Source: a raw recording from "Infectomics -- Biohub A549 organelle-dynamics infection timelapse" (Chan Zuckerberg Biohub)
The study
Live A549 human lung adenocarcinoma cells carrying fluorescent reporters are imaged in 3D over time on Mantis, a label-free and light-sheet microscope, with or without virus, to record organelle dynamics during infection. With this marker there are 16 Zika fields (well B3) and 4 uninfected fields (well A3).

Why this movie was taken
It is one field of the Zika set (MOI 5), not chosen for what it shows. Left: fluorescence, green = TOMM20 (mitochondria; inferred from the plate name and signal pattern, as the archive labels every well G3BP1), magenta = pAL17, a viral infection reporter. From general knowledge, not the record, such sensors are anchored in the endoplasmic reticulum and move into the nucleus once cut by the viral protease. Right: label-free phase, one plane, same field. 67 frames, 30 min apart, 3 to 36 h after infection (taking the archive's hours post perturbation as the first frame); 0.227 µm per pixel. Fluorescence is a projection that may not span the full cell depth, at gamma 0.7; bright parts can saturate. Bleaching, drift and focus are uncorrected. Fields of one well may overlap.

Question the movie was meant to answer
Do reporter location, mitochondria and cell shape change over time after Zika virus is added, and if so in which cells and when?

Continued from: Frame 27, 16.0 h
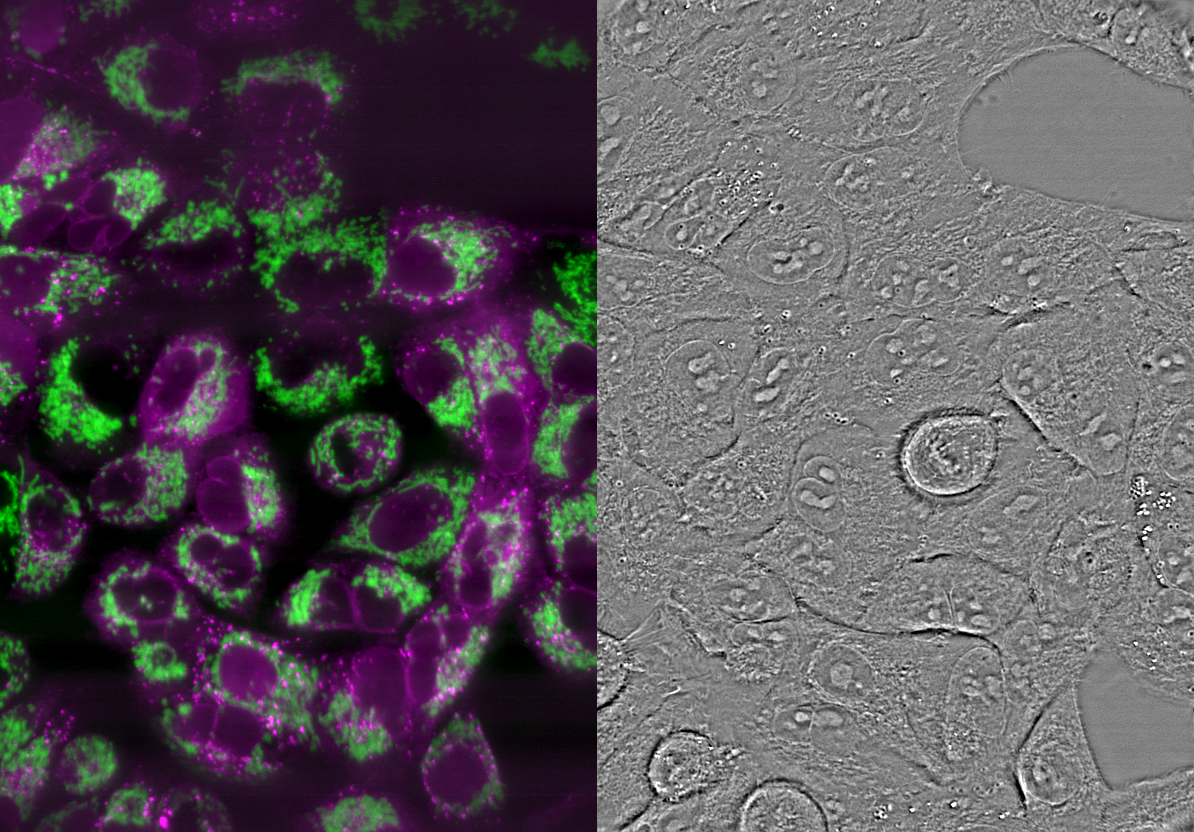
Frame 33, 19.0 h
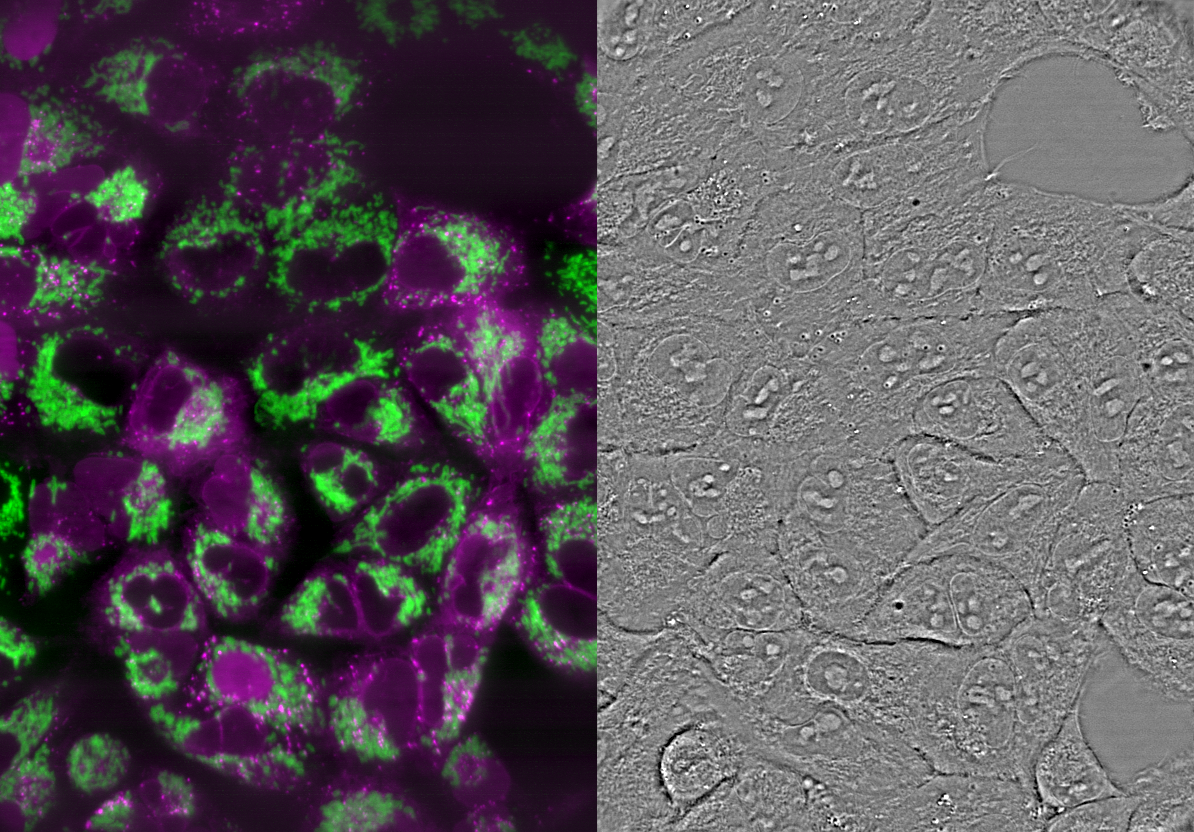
Reporter is now building up in several nuclei, as expected if viral protease is active in more than one cell. The strongest is in a cell of the lower cluster: from about 17 h its nucleus fills with pAL17, and by 19 h it is about two and a half times as bright as its own cytoplasm. The cell stays spread and its mitochondria still surround the nucleus without collapse, so any protease activity precedes obvious network damage; it began from a substantial baseline. The upper-left edge nucleus, dimmer overall, keeps rising to about three times its cytoplasm. The two daughters left of centre re-form nuclei that fill evenly with faint reporter by 17 to 18 h and brighten slightly by 19 h.

The spherical cell completes mitosis: its daughters are joined by a narrow waist at 17 h, lie apart by 17.5 h, and then flatten. The upper one spreads faster, gathering its mitochondria into a one-sided cap.

Beside the lower-right gap another cell divides. It rounds at 17 h and loses its nuclear outline; at 17.5 h phase shows two parallel bars, probably separating chromosomes, as the cortex blebs. By 19 h one daughter is respreading with an evenly filled nucleus, while the other is only partly in view at the field edge. The lower-left rounded cell blebs strongly at 18 h but regains a smoother outline, arguing against immediate lysis.

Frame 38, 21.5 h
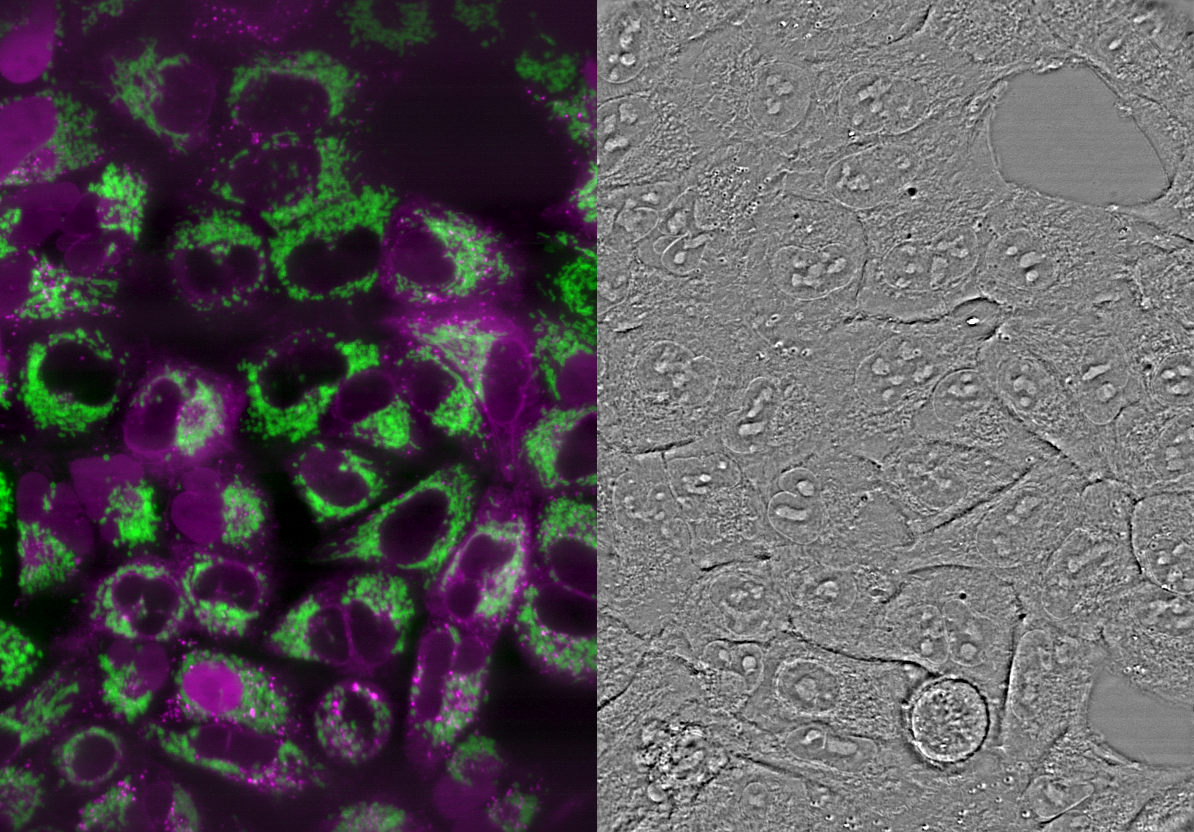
Nuclear reporter keeps spreading through the left side of the sheet. The lower-cluster candidate levels off from about 20 h at more than three times its cytoplasm, still spread and with mitochondria around its nucleus, so the rise is lasting and without visible organelle collapse. The upper-left nuclei, including multilobed ones, fill evenly above their cytoplasm, the two daughters left of centre brighten by about 40% from 19 h to 21.5 h, and the lobed nucleus beside them now looks evenly filled, though scarcely brighter. That both sisters rise together suggests they inherited the same infection or were infected alike.

The candidate's neighbour to the right rounds up abruptly, flat with a visible nucleus at 20.5 h and a compact sphere by 21.5 h. Its nuclear pAL17 is lost and mitochondria disperse around a clear centre, most likely mitosis, though no daughters have appeared. The daughter beside the lower-right gap has respread.

The lower-left rounded cell breaks again into refractile blebs by 19.5 h and stays blebbed to 21.5 h, while TOMM20 changes from a filled disc to a thin ring around a clear space. The same ring came with its blebbing at 18 h and then filled in, so it follows cell shape and does not by itself show apoptosis. This cell was abnormal from 3 h, so Zika need not be the cause.

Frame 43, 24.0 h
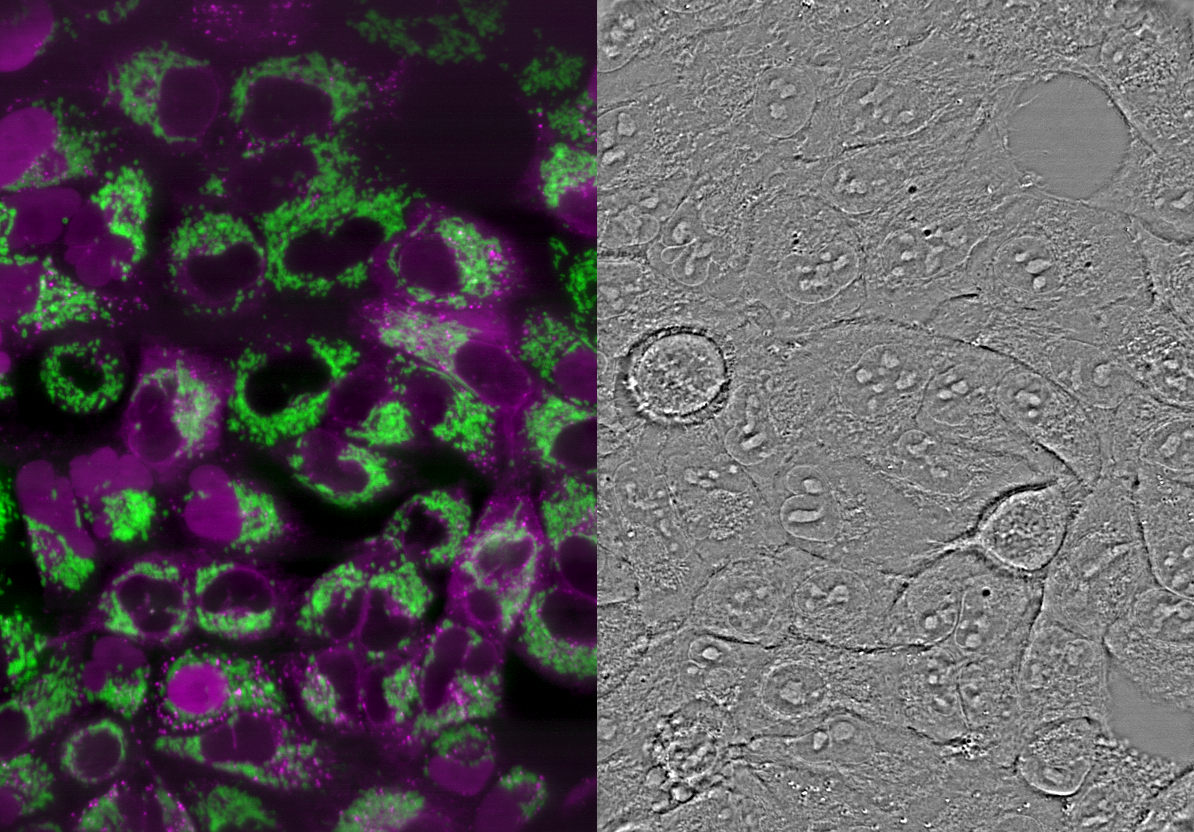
Division continues while more nuclei fill with reporter. The rounded neighbour of the infection candidate completes mitosis: it blebs at 22 h, splits by 22.5 h with one daughter flatter than the other, and by 24 h both lie spread around separate nuclei. Two more cells now retract: a large one on the left goes from pulling back its edges at 23.5 h to a sphere ringed by mitochondria at 24 h, and a long-tailed one right of centre contracts to a compact body still tethered by thin fibres. Mitotic entry is likely, especially for the first, but unproven.

The lower-left cell smooths into a rounded body at 22.5 to 23 h, when its mitochondria fill it again, then blebs once more. Such reversible blebbing suggests an active actomyosin cortex; stress remains plausible.

The candidate's nucleus holds its pAL17 without rounding or mitochondrial collapse, and it is clearly not alone. The lobed nucleus and both daughters left of centre gain a third to a half in brightness since about 21.5 h while the cytoplasm around them dims, and the upper-left group stays filled. The large cell entering mitosis on the left has a dark nucleus, so reporter-free cells are dividing too. The upper-right gap shrinks toward a circle, consistent with crawling or cable-driven closure.

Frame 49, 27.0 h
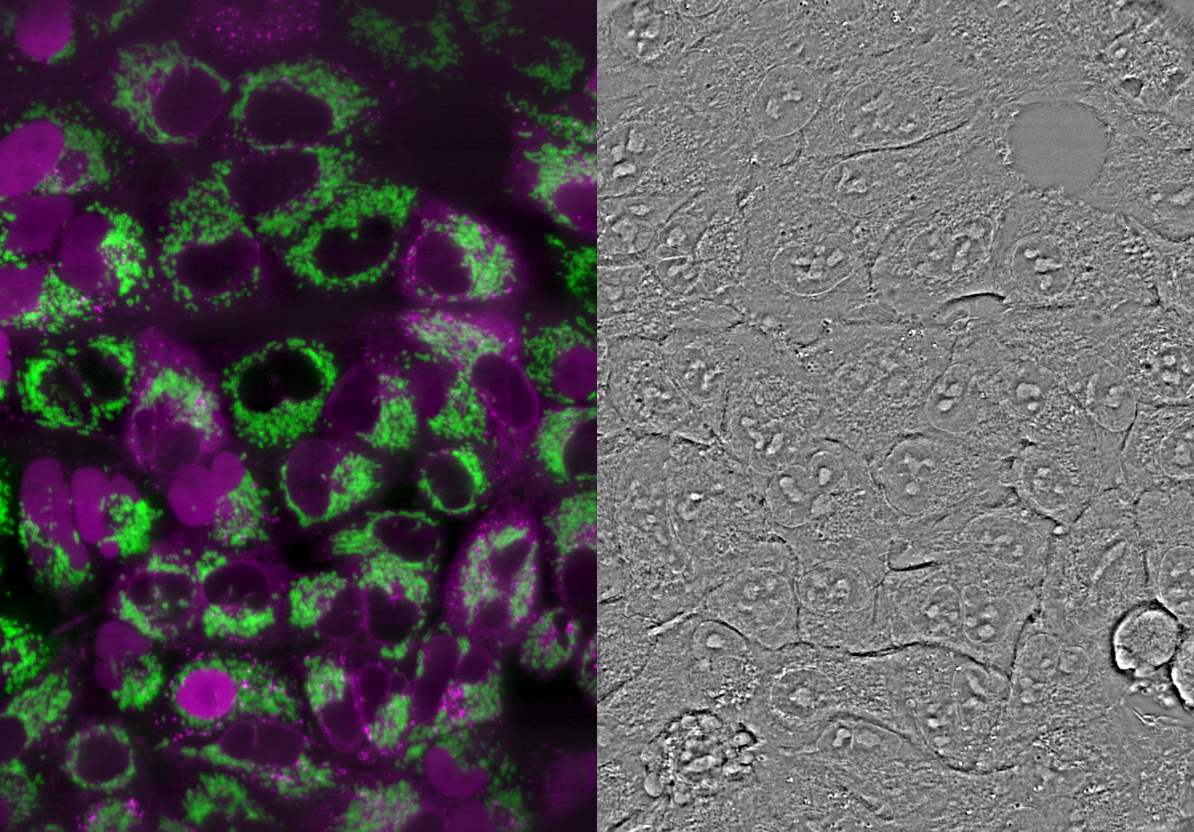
Three cells are in or just past division, so the population is still cycling at 27 h. The left-hand sphere pinches at 24.5 h with a blebbed surface and forms two smooth daughters by 25 h. By 27 h they are flat, with mitochondria framing two nuclei. The long-tailed cell also proves mitotic: it becomes a sphere at 24.5 h, then blebs and elongates at 25 h. Its daughters spread at different rates, one remaining rounded until about 26.5 h. A third cell, at the right edge, rounds by 26 h and is two adjoining bodies at 27 h, probably new daughters.

Reporter has now filled about a dozen nuclei above their own cytoplasm, mostly on the left: the candidate, which brightens further, the upper-left group with its multilobed nuclei, both daughters left of centre, the lobed nucleus, a small cell beside the candidate and the pair near the bottom edge. Others, in the upper centre and in the new left-hand daughters, stay dark inside their TOMM20 rings. This fits protease activity spreading unevenly through the sheet. The candidate's cell appears to pull back its edges around 26 h, then respreads by 27 h, so this was brief contraction rather than lasting rounding. Neighbours have all but closed the lower-right gap, and the upper-right one keeps shrinking. The lower-left cell remains blebbed.

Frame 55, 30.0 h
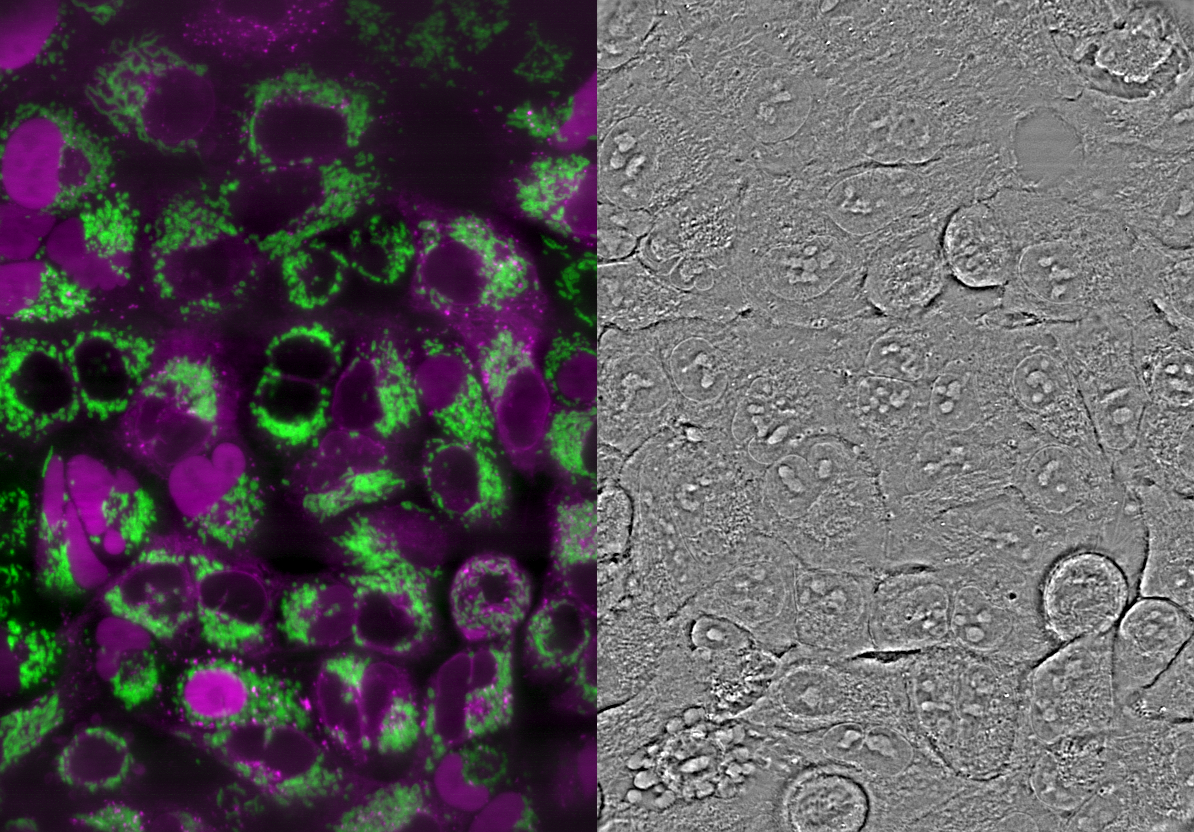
The cell cycle stays active at 30 h, with two more cells completing division. The central one goes from flat at 27 h to a sphere at 27.5 h, its mitochondria excluded from a clear centre. By 28.5 h it has become two flattening daughters, which by 30 h lie pressed along a pAL17-marked seam, with mitochondria on their outer sides and nucleoli reformed. The cell above rounds by 28.5 h, splits by 29.5 h, and one daughter spreads faster. Both pairs keep nuclei darker than their cytoplasm.

A cell at right that is rich in cytoplasmic pAL17 narrows by 29.5 h and is a sphere at 30 h, its mitochondria and reporter ringing a small clear centre. Another near the bottom edge also rounds. Mitosis is likely but unproven.

Reporter-filled nuclei continue to brighten. The candidate gains about a quarter since 27 h with its mitochondria still spread, the daughters left of centre and the lobed nucleus rise too, a nucleus at the top-right edge is strongly filled by 28 h, and one beside the right-hand strip begins to fill evenly. The lower-left cell's blebs separate into larger spheres, renewing the case for apoptosis, although its TOMM20 ring persists. A top-right cell also stays contracted and blebbed, perhaps dying, without a visible reporter-filled nucleus. Neighbours further narrow the upper-right gap.

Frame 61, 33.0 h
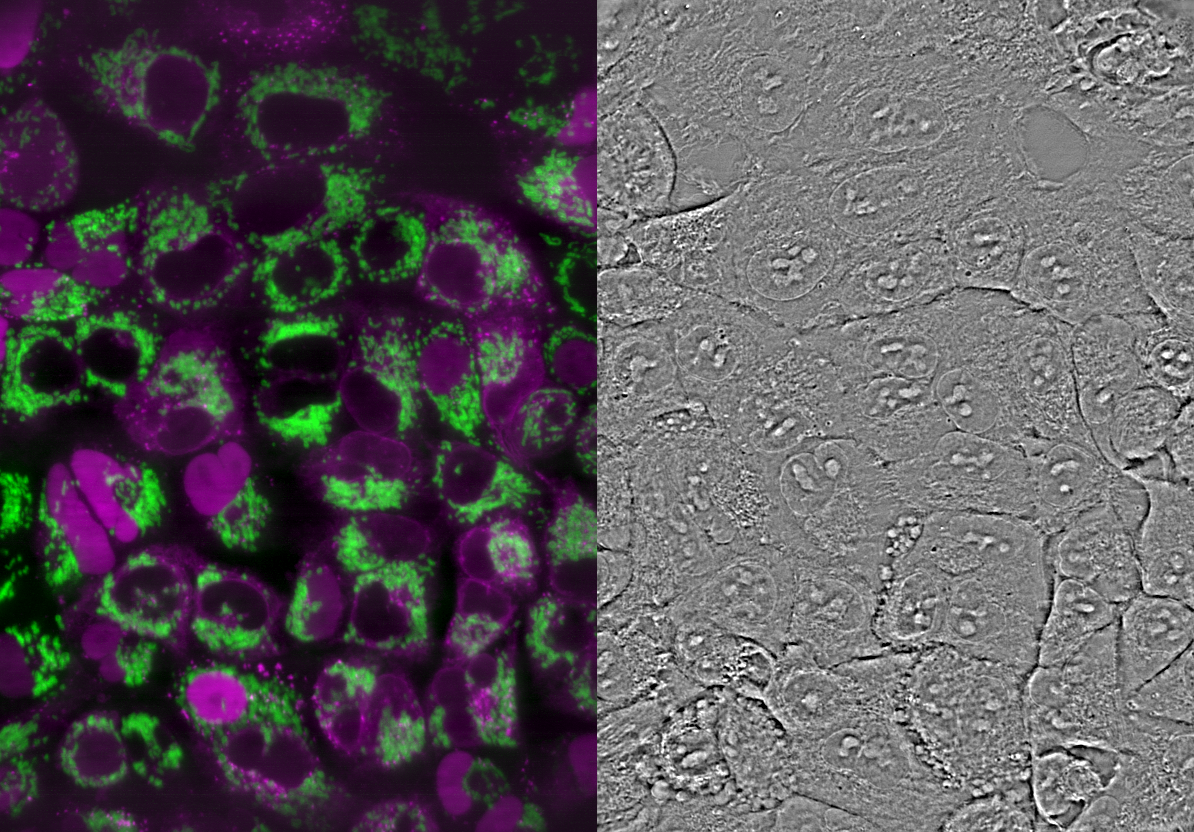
Several more cells go through mitosis. The sphere rich in cytoplasmic pAL17 splits by 30.5 h, and by 33 h its daughters are flat, with distinct nuclei and mitochondria gathered beside them. Those nuclei stay darker than the cytoplasm, so this shows high reporter expression rather than an infected cell dividing. The cell at the bottom edge blebs at 30.5 h and has become two bodies by 31 to 31.5 h, one of them pressed against the lower-left blebbing cell. A cell at the right edge rounds at 31.5 h with scattered mitochondria and flattens again, probably another division partly out of view.

At the upper left, a cell with a strongly filled nucleus is the better test. Between 31.5 and 32 h its nuclear pAL17 spreads evenly through the whole cell, which then rounds with scattered mitochondria. That is what freed, soluble reporter should do when the nuclear envelope opens for mitosis, so a reporter-positive cell is entering division.

The infection candidate keeps its nuclear signal and granular mitochondria, among a dozen or more filled nuclei. Cells are also pulling apart at lower-centre and right-hand borders, and some edges carry rows of refractile blebs. Two reporter-positive cells now contract without losing nuclear signal: one near the bottom, and the small cell beside the candidate, which turns granular and refractile. Infection stress is possible, but blebbing was present at 3 h too. Closure of the upper-right gap has nearly stalled.

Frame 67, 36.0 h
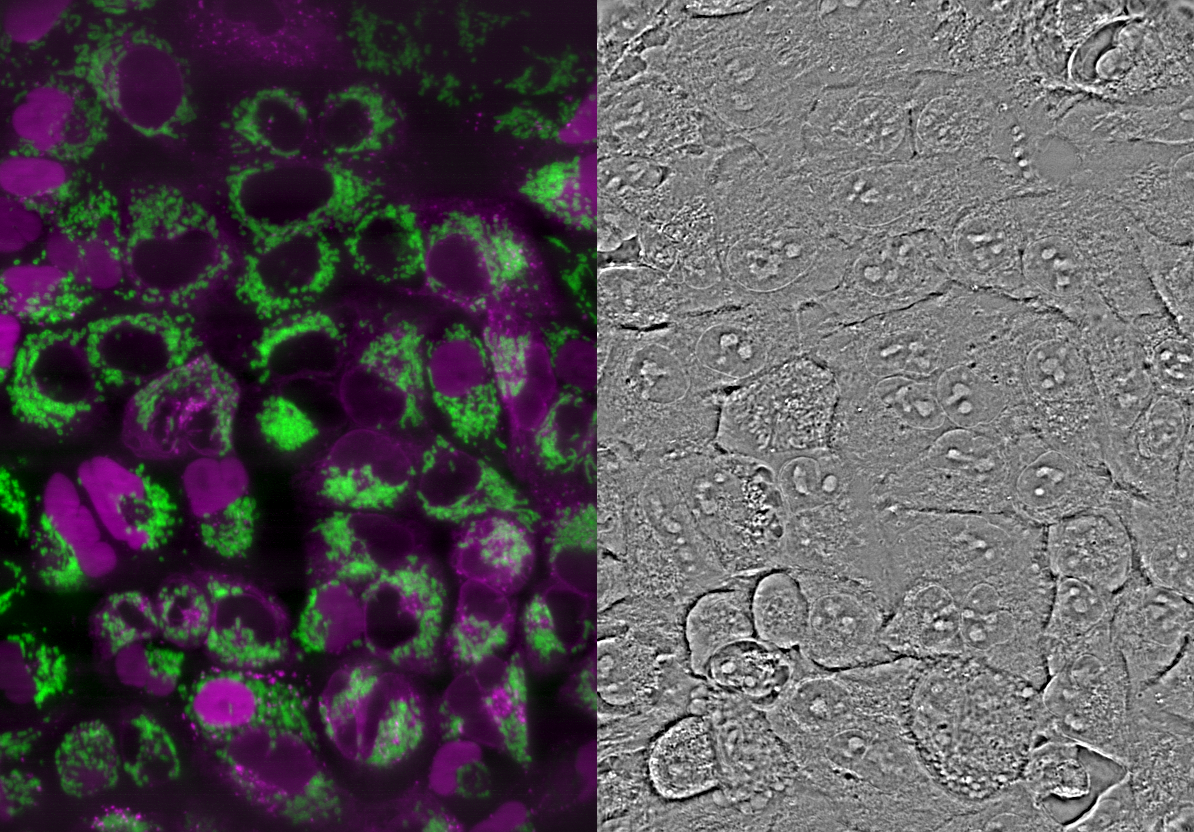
Mitosis continues at 36 h, now including a reporter-positive cell. The upper-left cell is two bodies at 33.5 h; pAL17 begins to re-enter both nuclei at 34 h and fills them by 34.5 to 36 h, so soluble reporter is handed to both daughters and re-imported. The upper cell rounds by 34.5 h, and by 36 h its two daughters are flat, with mitochondria around separate nuclei. In the lower-left cluster a dark-nucleus cell is a sphere at 35 h, its mitochondria scattered, pinches with blebs at 35.5 h and is two bodies at 36 h. A cell left of centre has just retracted to a polygon and lost its clear nuclear outline, probably entering mitosis.

One central sister gathers its mitochondria into a compact patch at 34.5 h while its dark nucleus looks normal, so repositioning is likelier than damage. Some reporter-filled cells change differently: the bottom cell stays contracted around a crescent-shaped nucleus, the small cell beside the candidate rounds into a granular body, and one daughter left of centre shows refractile blebs at its margin from about 35 h. All keep nuclear pAL17, so these are not mitoses; infection stress or early death is possible.

The infection candidate stays spread, its nuclear pAL17 high though slightly down from its 30 to 32 h peak. About fifteen nuclei are now filled while others remain dark, so at MOI 5 viral activity, as this reporter reads it, is uneven between neighbours.

